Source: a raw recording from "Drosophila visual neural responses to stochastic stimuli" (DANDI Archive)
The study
The authors image neurons of the motion-detection circuit in the optic lobe of living fruit flies during visual stimulation. T4 (light edges) and T5 (dark edges) are direction-selective cells; T4 receives excitation from Mi1 and Tm3 and inhibition from Mi4 and the amacrine cell CT1. The collection was made to ask how the timing of such inputs affects speed tuning, by altering ion channel expression in single cell types.

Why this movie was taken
It is one recording of many, from a female labelled T4T5_GC6f_Mi4, by its label a control with the Mi4 driver and no manipulation. T4 and T5 express GCaMP6f (brighter when calcium rises), imaged by two-photon at 930 nm. Left: fluorescence, fixed contrast. Right: dF/F against each pixel's 25th percentile in this clip, black -32.8% to white +301.7%. The clip is the first 59.69 s (raw frames 1-780 of 12762), four frames averaged, about 0.31 s per movie frame if the stated 13 Hz is right; faster changes are blurred. Frames appear already motion-corrected, so black margins and jumps can occur; bleaching is uncorrected. Horizontal stripes or uniform flicker are probably stray stimulus light. Stimulus identity and times are not stored; scale is unknown; orientation may be rotated or mirrored.

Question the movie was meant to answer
Does the calcium signal of T4 and T5 cells change during this part of a visual stimulus session in a control fly, and if so where and when?

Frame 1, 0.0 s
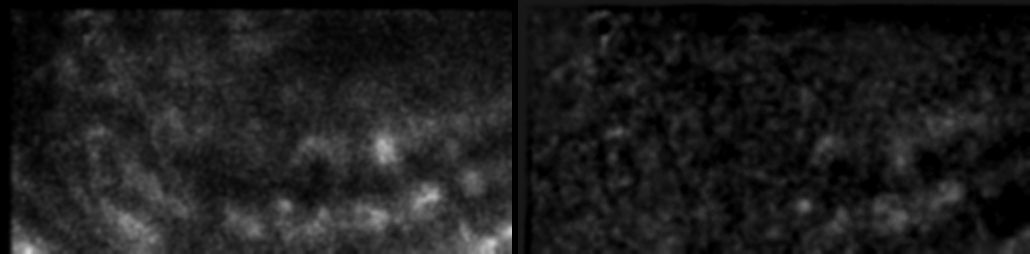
T4 and T5 cells, the fly's first strongly direction-selective neurons, are close to rest here. Each T4 cell spreads its dendrites over about seven columns in the medulla (PMC5435463), and T5 dendrites lie in the lobula. In T4, excitation from Mi1 and Tm3 and inhibition from Mi4 and CT1 arrive with different time courses, so motion in the preferred direction depolarises the cell and lets calcium in. Other work shows that both types send axons to four lobula plate layers, one per preferred direction (PMC5582866). The curved, beaded bands separated by a dim gap are probably such layers, with clustered terminals as the beads, though the frame alone cannot prove this, exclude dendrites or separate T4 from T5.

The study asks how input timing sets speed tuning; this Mi4-driver control should show the unaltered circuit. GCaMP6f is weak and patchy now: dF/F is low over most of the tissue and modestly raised in beads along the lower band and part of the upper one, while parts of the gap beside them lie below baseline. Bright beads next to a darkened gap are what sharper focus alone would give, so this pattern is weak evidence for raised calcium. The brightest upper-band bead is barely raised, so its brightness mostly reflects indicator level or resting calcium.

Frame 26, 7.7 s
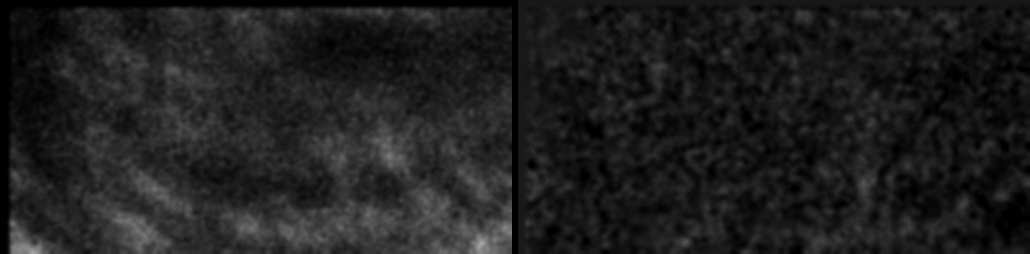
A small group of T4/T5 processes probably raises its calcium and then returns to baseline, while most of the population stays quiet. The beads raised along the lower band at the start are already much weaker by 0.3 s, too fast for calcium clearance, so they were probably mostly a matter of focus. Meanwhile dF/F rises where the bands leave the field on the bright-corner side, exceeds 100% by about 1.2 s, peaks near 1.8 s, declines from about 4.3 s and is nearly gone by 6.5 to 7.7 s.

GCaMP6f usually decays within about a second, so this persistence suggests sustained or repeated input rather than one brief transient. Such a local response would fit T4/T5 cells with small receptive fields, a few of them receiving suitable input, but spontaneous activity is equally possible. Tissue movement may add to the signal, since the opposite margin also lights up at 2.5 and 3.7 s; the patch outlasts that margin signal, which favours some real calcium change. By 7.7 s the beads look smeared, probably from movement, with no clear calcium response.

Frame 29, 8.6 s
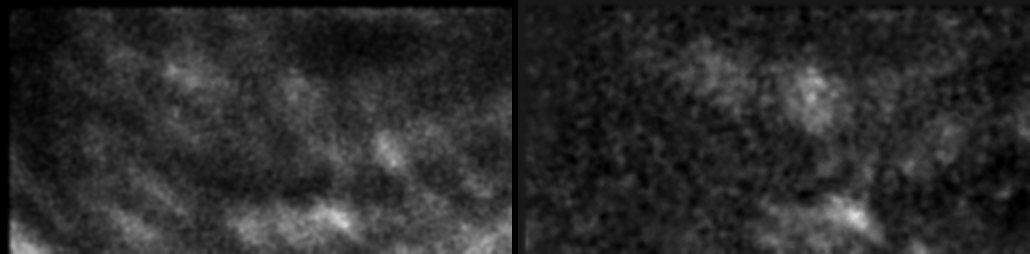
Several separate groups of T4/T5 processes now raise their calcium almost together, the clearest response so far, probably because the visual scene has begun to brighten. By 8.0 s dF/F is rising in the lower band and faintly in the upper tissue. By 8.6 s the lower patch has widened and its core approaches the top of the dF/F scale, while two upper patches have strengthened, the one further from the bright corner appearing last. A smaller patch toward the bright corner is clearest at 8.3 s, then weakens.

From 8.3 s a second signal rises by about the same amount in bright and dim tissue. Calcium in labelled cells would scale with the indicator, so this uniform rise is most likely stray light from a brightening screen. Local calcium rising with it makes visual drive likely, and in other work T4 cells answer brightness increments (PMC5582866), so T4 is the better candidate here. The climb over 0.6 to 0.9 s suggests continued input, with GCaMP6f summing successive calcium entry. If the bands are lobula plate layers, the stimulus may be exciting cells with different preferred directions, or at several visual positions. The beads sharpen after 7.7 s, but the brightest upper-band bead does so with little dF/F rise, so refocusing alone is unlikely.

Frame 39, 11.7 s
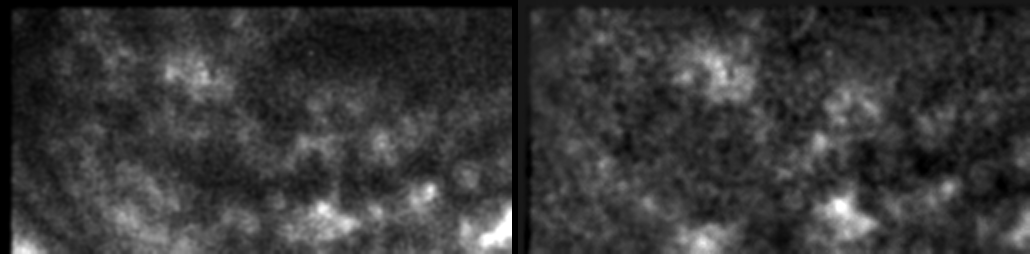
The T4/T5 population shifts from one shared, stationary response to a band of activity that travels along the tissue, probably as a moving edge crosses successive points of visual space. The central lower-band patch is highest from 9.2 to 9.8 s and weaker by 11.1 s, and the upper groups decline. At 10.8 s calcium rises at the far end, away from the bright corner, in both the lower and the upper tissue; by 11.4 s each response has moved along its own row of processes, and by 11.7 s it reaches an upper patch and a lower-band group nearer the centre. The places left behind return to baseline within about 0.6 s.

This orderly shift is what a retinotopic array of small-field motion detectors should show, each column active briefly as the edge passes. The two rows advance almost in step, as expected if they share an aligned map of the visual field. The uniform stray light keeps growing meanwhile, which fits a bright region spreading across the screen and favours T4. The beads blur and sharpen about every 0.9 s here, which modulates amplitudes, as in the lower patch's dip at 11.1 s and recovery at 11.7 s, but would not make activity advance steadily in one direction.

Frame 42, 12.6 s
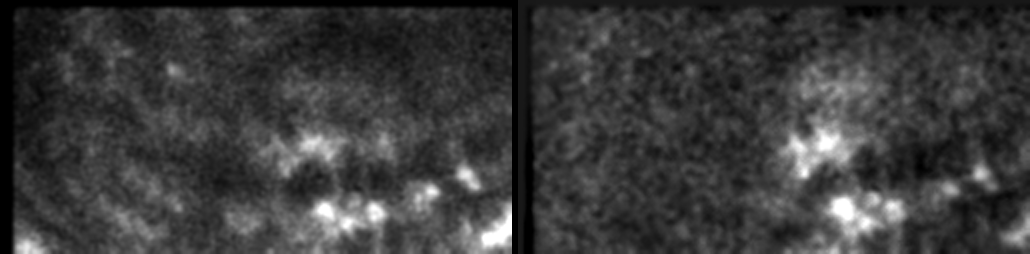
The travelling T4/T5 response arrives at the centre of the tissue and becomes two facing clusters on either side of the dim gap. The upper patch and lower-band group that were active at 11.7 s both fade by 12.3 s, as the edge presumably leaves their receptive fields. The central lower-band patch stays active and by 12.6 s includes beads on its bright-corner side. Across the gap, processes on the edge of the upper band rise at 12.3 s, then approach the top of the dF/F scale at 12.6 s, with weaker upper tissue beyond them.

That abrupt rise fits a fresh burst of calcium entry, next in the sequence that began at the far end about 1.8 s earlier. Lobula plate layers share one map of visual space, so if these bands are layers, the facing clusters may be cells viewing similar places but tuned to different directions; this remains a guess. Tissue smears at 12.0 to 12.3 s and then sharpens, which may exaggerate the step. However, the new cluster far exceeds its sharp 11.7 s level, while the faded upper group stays low after refocusing, so real calcium change is likely.

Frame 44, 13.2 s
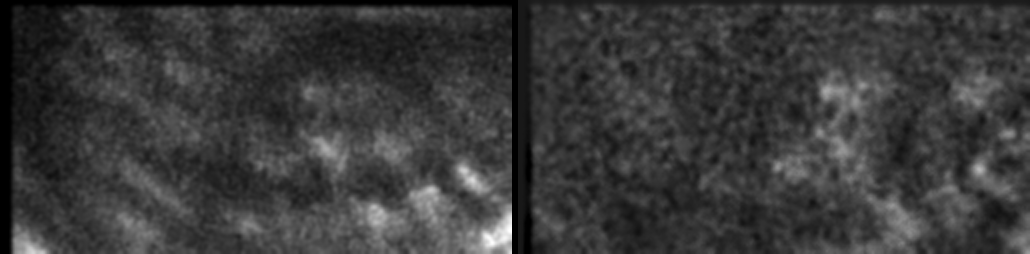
The travelling T4/T5 response moves on from the centre, so the facing clusters lose most of their calcium signal while groups nearer the bright corner begin to respond. The central lower patch drops steeply by 12.9 s and is near baseline by 13.2 s, and the upper-band cluster shrinks to one strong core at 12.9 s, then fades. Beyond it, a group in the upper tissue strengthens by 12.9 s and then weakens, while another toward the bright corner appears by 12.9 s and is still present at 13.2 s. Lower-band processes on the bright-corner side also remain moderately active.

The central lower patch loses most of its signal within 0.3 s, faster than GCaMP6f decay alone, and the tissue smears then, so movement probably hastens the fall. It keeps falling in the next frame, however, in step with the upper-band core, which fits calcium entry ending as the edge passes. Input is probably moving to other columns, as the shift toward the bright corner continues in the same direction as before.

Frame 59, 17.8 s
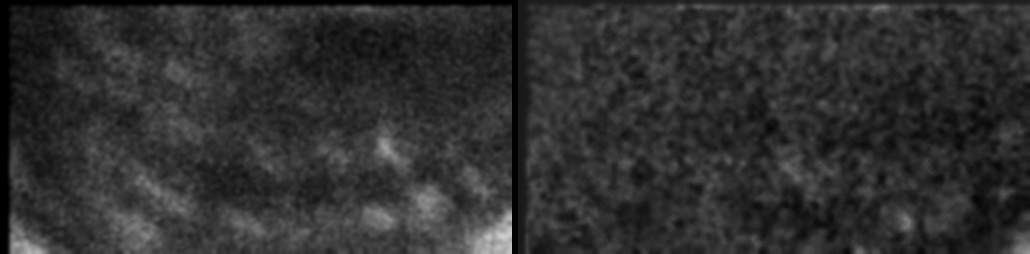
T4/T5 activity reaches the bright-corner side as one strongly active strip, then contracts to a single lower-band patch that fades slowly. At 13.5 s beads along the lower band, from just beyond the former central patch to the bright-corner margin, reach the top of the dF/F scale, and upper tissue on that side is active too. This completes a passage across the field that took about 2.7 s from the far end. The upper group and the marginal beads fade by about 15 s, leaving the lower patch at the strip's inner end; it stays strong to 16.3 s, has about halved by 17.2 s and is only a small spot at 17.8 s.

This patch is the neighbour of the central patch active at 8 to 12.6 s, which is silent now. Its four-second decline outlives a GCaMP6f transient, so calcium entry probably continued or tapered after the edge passed. Stray light has meanwhile settled at a steady high level, suggesting a bright, unchanging screen, in which motion detectors should fall silent. The brightest upper-band bead stays visible with little dF/F, again suggesting high baseline fluorescence.

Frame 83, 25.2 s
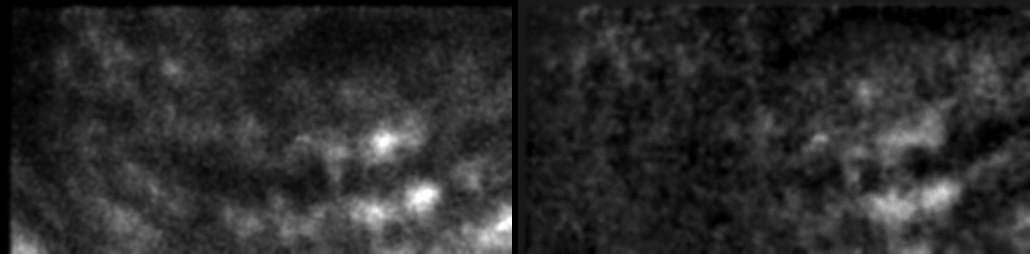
T4/T5 cells stay near baseline for about four seconds under a steady stray-light level, then a new response travels across the tissue as that light falls. From 17.8 to 20.3 s only faint spots remain, although the beads stay visible, as expected of motion detectors facing an unchanging bright scene. Stray light declines from about 21.5 s. By 22.2 s the corner-side lower patch and upper tissue toward the bright corner are rising, and at 23.1 s two strong groups appear at the far end, away from that corner. From there activity moves inward through the upper tissue, weakening by 24.0 to 24.3 s, while the lower patch persists. By 25.2 s the lower patch, its bright-corner-side bead and the facing upper-band processes are active together.

A dark edge sweeping the screen would explain both the falling light and the travelling response, and in other work T5 cells answer brightness decrements (PMC5582866); T5 is therefore the likelier source now, though the label does not show it. The facing upper-band group had already been raised since 24.3 s, so sharper focus at 25.2 s may enhance it but did not create it.

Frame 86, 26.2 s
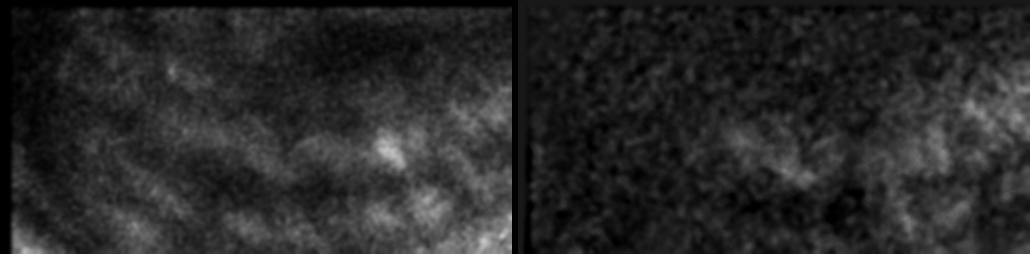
The facing T4/T5 clusters lose their strong calcium signal over about a second, and weaker activity spreads along the upper band and to the bright-corner side, as if the travelling input were leaving the field there. The upper-band cluster and the lower band's bright-corner-side bead start to fall by 25.5 s, while the neighbouring lower patch sharpens to a core near the top of the scale. That patch weakens by 25.8 s and is low by 26.2 s. Calcium signal meanwhile rises mildly in the upper band away from the bright corner by 25.8 s, and in upper tissue at the bright-corner-side margin, clearest at 26.2 s.

The staggered losses suggest that calcium entry ends at different times in different groups, as a dark edge passes their receptive fields; stray light has now dropped to roughly a fifth of its plateau. The lower beads blur as they dim, so focus affects the exact steps. The new upper-band and marginal rises persist through 25.8 and 26.2 s, which favours weak real responses over a single-frame refocusing, though other processes moving into focus cannot be excluded.

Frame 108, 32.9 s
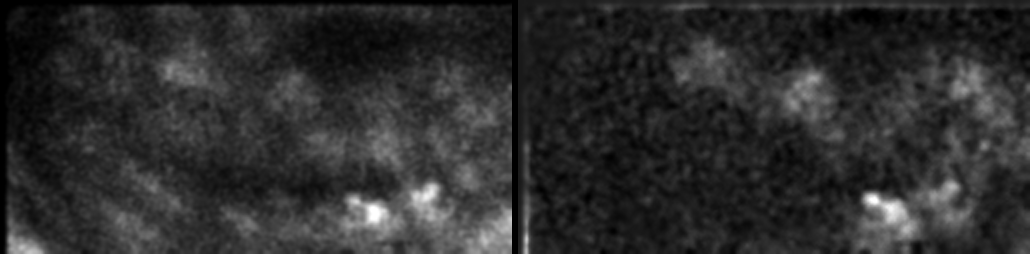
T4/T5 activity narrows to one sustained group while the scene is probably dark, then, after a lull, spreads to several groups as stray light rises again. By 27.4 s the diffuse activity has mostly faded, while processes at the bright-corner-side margin approach the top of the dF/F scale. They stay active through 30.8 s and are weak by 31.7 s, when almost everything else is quiet. Stray light starts to climb at about 32.3 s, and by 32.9 s the corner-side lower patch and its neighbour bead are strongly active, with weaker groups in the upper tissue.

The marginal response outlasts single GCaMP6f transients, so its input was sustained or repeated. The same margin was active at about 1 to 5 s, also under low stray light, so these cells may respond after a darkening or to darkness itself. Marginal group, lull, brightening and multi-group response have now occurred twice, about 24 to 25 s apart, which makes a repeating stimulus likely. The repeat is not exact: two upper groups return where they were at 8.6 s, but the strong lower patch now lies on the bright-corner side of the earlier one. Tissue shift probably adds to the last change, yet the lower beads far exceed their quiet-period brightness, favouring real calcium entry.

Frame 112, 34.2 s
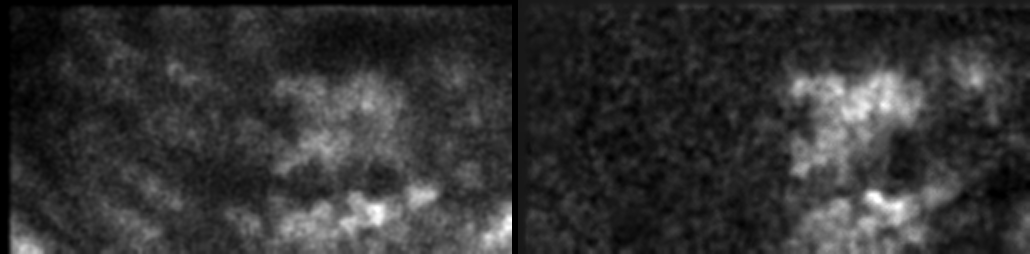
T4/T5 activity recruits more neighbouring processes along the lower band, away from the bright corner, then spreads to a large group across the gap, probably as a bright edge advances over visual space. By 33.2 s the two lower groups join into one strongly active strip that adds beads away from the bright corner, including the central patch of the first response, while an upper group on the bright-corner side strengthens. The farthest upper group fades by 33.5 s. Upper tissue facing the strip rises weakly at 33.8 s and becomes a broad active region by 34.2 s, as the lower response loses strength but widens.

Both active regions end at a similar position along the bands. If the bands are retinotopically aligned layers, this could mark the present position of the edge, with all columns beyond it still waiting. In the lower band the advance is away from the bright corner, opposite to the 10.8 to 13.5 s response, so the stimulus has probably changed direction. Tissue blurs at 33.5 to 33.8 s and then shifts, which may exaggerate the last step. Tissue beyond the shared boundary stays near baseline, however, so field-wide refocusing alone is unlikely.

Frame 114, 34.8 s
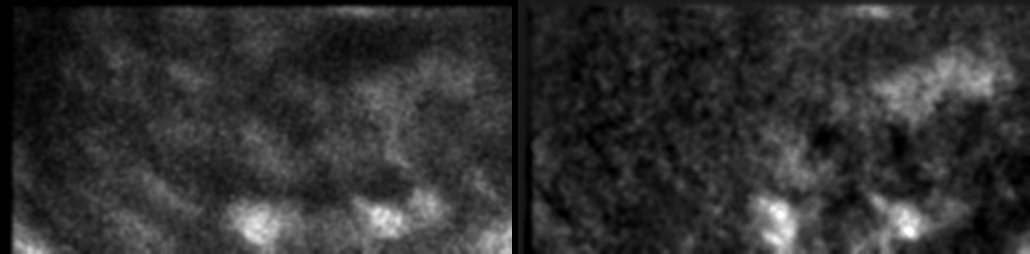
T4/T5 activity keeps advancing along the lower band, away from the bright corner, and breaks into separate groups. At 34.5 s processes at the far end of the lower strip jump from near baseline to the top of the dF/F scale; they remain strong, though weaker, at 34.8 s. The beads between them and the corner-side lower patch fade, while that patch keeps a bright core. Across the gap, the broad response shrinks by 34.5 s to a very strong core, which by 34.8 s gives way to signal extending toward the bright-corner side.

The new group probably reflects fresh calcium entry in the next columns along, because the neighbouring beads stay sharp and in place as it appears. It reaches past the boundary both regions shared at 34.2 s, as expected if that boundary was a moving edge rather than a fixed limit of stimulation. The upper tissue instead shifts toward the bright corner, so one stimulus drives the two sets of processes in opposite order; they may belong to regions whose visual maps run differently, or to cells with other preferred directions. The upper core's collapse within 0.3 s seems too fast for GCaMP6f decay alone, so tissue movement probably contributes.

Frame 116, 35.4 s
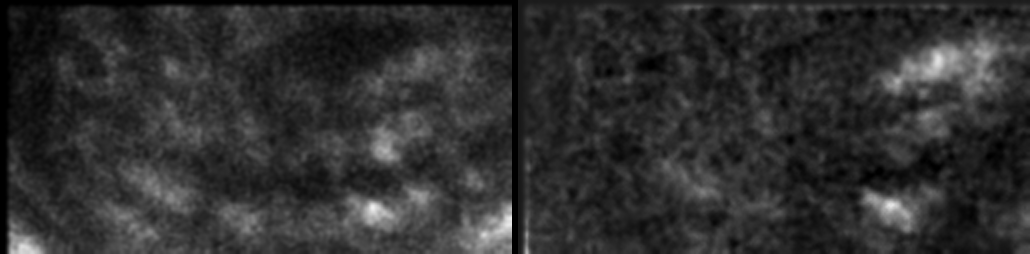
T4/T5 activity contracts to two lasting groups on the bright-corner side, while the lower-band group recruited at 34.5 s switches off. That group falls from near the top of the dF/F scale at 34.8 s to weak at 35.1 s and close to baseline at 35.4 s, and the weaker signal facing it across the gap fades too. Its bead stays visible, only dimmer, so the fall is probably mostly real. A faint response then appears still farther from the bright corner at 35.4 s, so the advance seems to continue, much weakened. The brief group lasted about a second, which fits one short burst of calcium entry as the edge passed, followed by calcium clearance and GCaMP6f decay, unlike the sustained corner-side patch, which keeps a strong core throughout.

The upper group toward the bright corner stays strong and, by 35.4 s, has sharpened into a compact strip, so the diffuse signal at 34.8 s included real calcium. Refocusing may add to its sharper look: the brightest upper-band bead also reappears, with little dF/F increase. The different durations suggest that some columns receive only a passing edge, whereas others get longer input or adapt less.

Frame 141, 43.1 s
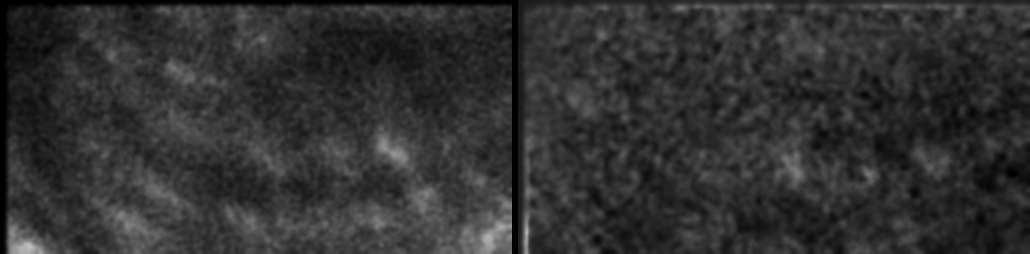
T4/T5 activity reaches a three-group peak, then drops into a population-wide lull as the scene probably becomes steadily bright. By 36.6 s the upper-band processes facing the corner-side lower patch approach the top of the dF/F scale, while that patch and the upper strip toward the bright corner are active. By 37.8 s the facing cluster has nearly faded and the strip is weaker, but the lower patch has widened away from the bright corner. All three are near baseline by about 39 s, and only faint spots remain through 43.1 s.

The staggered decline suggests that separate inputs end at different times, with calcium cleared once entry stops. Stray light rises again from 36.3 s, reaches a maximum near 37.2 s and then stays high through 43.1 s, as it did during the quiet at 17.8 to 20.3 s. Steady brightness without calcium responses is what motion detectors should show, and argues that movement or brightness change, rather than light level, drove the earlier responses. The lower beads also blur at times, but the upper-band bead is sharp again at 43.1 s with little dF/F, so the lull is probably largely real. The lower patch fades sooner than at 13.5 to 17.8 s, so the two brightenings are not identical.

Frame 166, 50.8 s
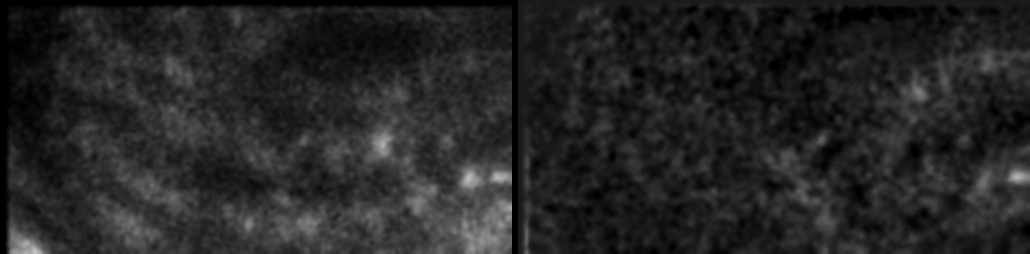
T4/T5 cells come out of the lull as a response travels along both bands, away from the bright corner, while stray light falls. Calcium stays low through 44.3 s, then rises at the bright-corner-side margin by 45.5 s. At 46.5 s strong groups appear in the central lower band and, more weakly, across the gap and upper tissue. The response passes to processes farther along by 47.4 s and to a group near the far end by 48.0 to 48.3 s, which fades by 49.5 s. The central lower patch does not move on; it stays at the top of the dF/F scale until about 48.6 s and is weak by 49.5 s. At 50.8 s the strongest signal is in a bead at the bright-corner-side margin.

The falling light fits a dark edge, which would favour T5. A falling-light response also occurred at about 22 to 26.5 s, but it entered at the far end and moved toward the bright corner. The reversed order, and the different lower patch, suggest the same kind of edge moving the other way, with cells of other preferred directions responding. Focus shifts somewhat, but a steady advance over nearly two seconds cannot come from refocusing.

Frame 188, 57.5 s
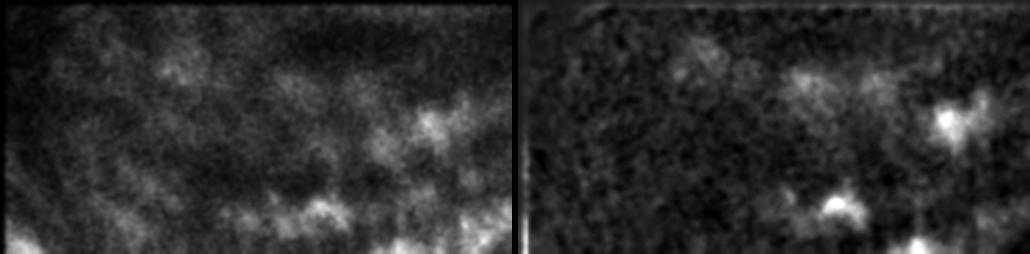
T4/T5 activity narrows to a fading marginal group, falls almost silent, then returns in several separate groups as stray light rises for the third time. Processes at the bright-corner-side margin are still strong at 52.0 s, weaken through 54.2 s and are low by 55.4 s. The quiet is probably real, because the brightest upper-band bead stays sharp without a dF/F rise. An upper-band cluster toward the bright corner starts first, at 56.6 s; three upper groups follow by 57.2 s; and at 57.5 s the central lower patch joins, with the cluster at the top of the dF/F scale.

Marginal response in the dark phase, lull and multi-group burst have now occurred three times, with bursts near 8.6, 32.9 and 57.5 s. Spontaneous activity would not keep such spacing in step with the stray light, so a stimulus changing about every 24 to 25 s is very likely. This burst uses mostly the places active at 8 to 10 s, including the central lower patch, rather than the corner-side patch of 32.9 s. The full sequence may therefore take two such steps, about 49 s, with the middle one moving in another direction. The upper-band bead blurs at 57.5 s, so tissue shift may alter amplitudes.

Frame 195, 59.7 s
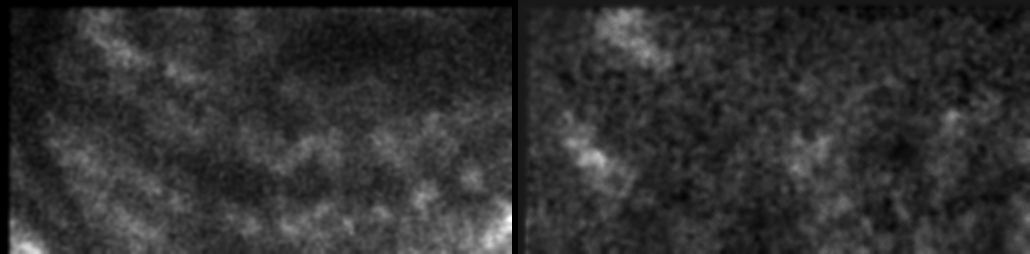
T4/T5 activity leaves the groups that burst at 57.5 s and appears in processes at the far end, away from the bright corner, where the 10.8 s sweep also began. The central lower patch drops within 0.3 s, too fast for GCaMP6f decay alone; its beads smear at the same moment, and the patch partly recovers at 58.8 s, so movement exaggerates the dip. The upper-band cluster toward the bright corner stays strong through 58.8 s and then loses most of its signal in about 0.9 s, and the other upper groups are near baseline by 59.1 s. A group at the far end of the lower tissue rises by 59.4 s, and a second, in upper tissue, by 59.7 s, with the first still active.

The same two far-end places rose at 10.8 to 11.1 s, about 48.6 s earlier and at the same delay after the brightening began. This timing supports a repeating stimulus whose bright edge enters that part of visual space late, and since stray light is still rising, T4 is again the likelier source. The bands there also sharpen, so refocusing may add something. The lower strip active at 34.2 s has no counterpart, as expected if that middle step moved in another direction.

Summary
T4 and T5 cells compare inputs with different timing from neighbouring visual columns, and in T4, Mi1/Tm3 excitation is set against Mi4/CT1 inhibition. Preferred motion depolarises them, calcium enters and GCaMP6f brightens. Here a uniform background, equal in bright and dim tissue and so most likely stray screen light, rises at 8 to 13 s, holds, falls at 21.5 to 28 s, rises at 32.3 to 37 s, holds, falls at 46 to 53 s and rises again from 56.6 s. Most local calcium responses cluster in these changes; the steady bright phases (about 18 to 21 and 39 to 44 s) are nearly silent. Several groups rose together by 8.6 s; activity then swept from the far end at 10.8 s through the facing clusters at 12.6 s to the bright-corner side at 13.5 s. A second sweep in that direction ran from 23.1 to about 26.5 s. From 33.2 to 35.4 s the lower band advanced the opposite way while upper tissue moved toward the bright corner, and from 46.5 to 48.3 s activity travelled away from that corner. The burst at 57.5 s resembles the first, and the far end was active again by 59.7 s. One marginal group stayed active in each dark phase.

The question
Largely answered. T4/T5 calcium clearly changes, in local groups and travelling sweeps rather than uniformly, mainly while the scene brightens or darkens. Most responses lie in two neighbouring lower-band patches, facing upper-band processes, upper tissue and the bright-corner margin; the far end responds briefly as sweeps enter or leave (10.8, 23.1, 48.3, 59.7 s). The uniform background follows the same timetable in five other flies' recordings, so stimulus drive is well supported although stimulus times are not stored. Tissue movement alters some amplitudes. The movie cannot separate T4 from T5, prove the edge directions, or establish speed tuning.

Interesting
1. Brightening and darkening alternate with a step of about 24.6 s, but the pattern of active groups at 8 to 11 s returns best after about 49 s. A stimulus repeating over two steps is likely (high confidence for the 24.6 s step, moderate for 49 s). Autocorrelation over all 12762 frames, compared with stimulus logs, would test this.

2. Sweeps during falling light ran toward the bright corner at 23 to 26 s and away from it at 46.5 to 48.3 s. Dark edges moving in opposite directions, recruiting T5 cells of different preferred directions, could explain this; rising-light responses would then be mostly T4 (moderate confidence). At 33 to 35 s the lower and upper tissue moved in opposite order, so their visual maps may run differently (low confidence). Mapping receptive fields, with T4 and T5 labelled separately, would distinguish these.

3. Some places respond for only about a second as a sweep passes (34.5 to 35.4 s), whereas the corner-side lower patch persisted into the bright phase (13.5 to about 17.5 s) and the marginal group lasted several seconds in the dark. Cells may differ in adaptation or in input duration (moderate confidence that durations differ, low for cause). Identical local edges at each receptive field would test this.

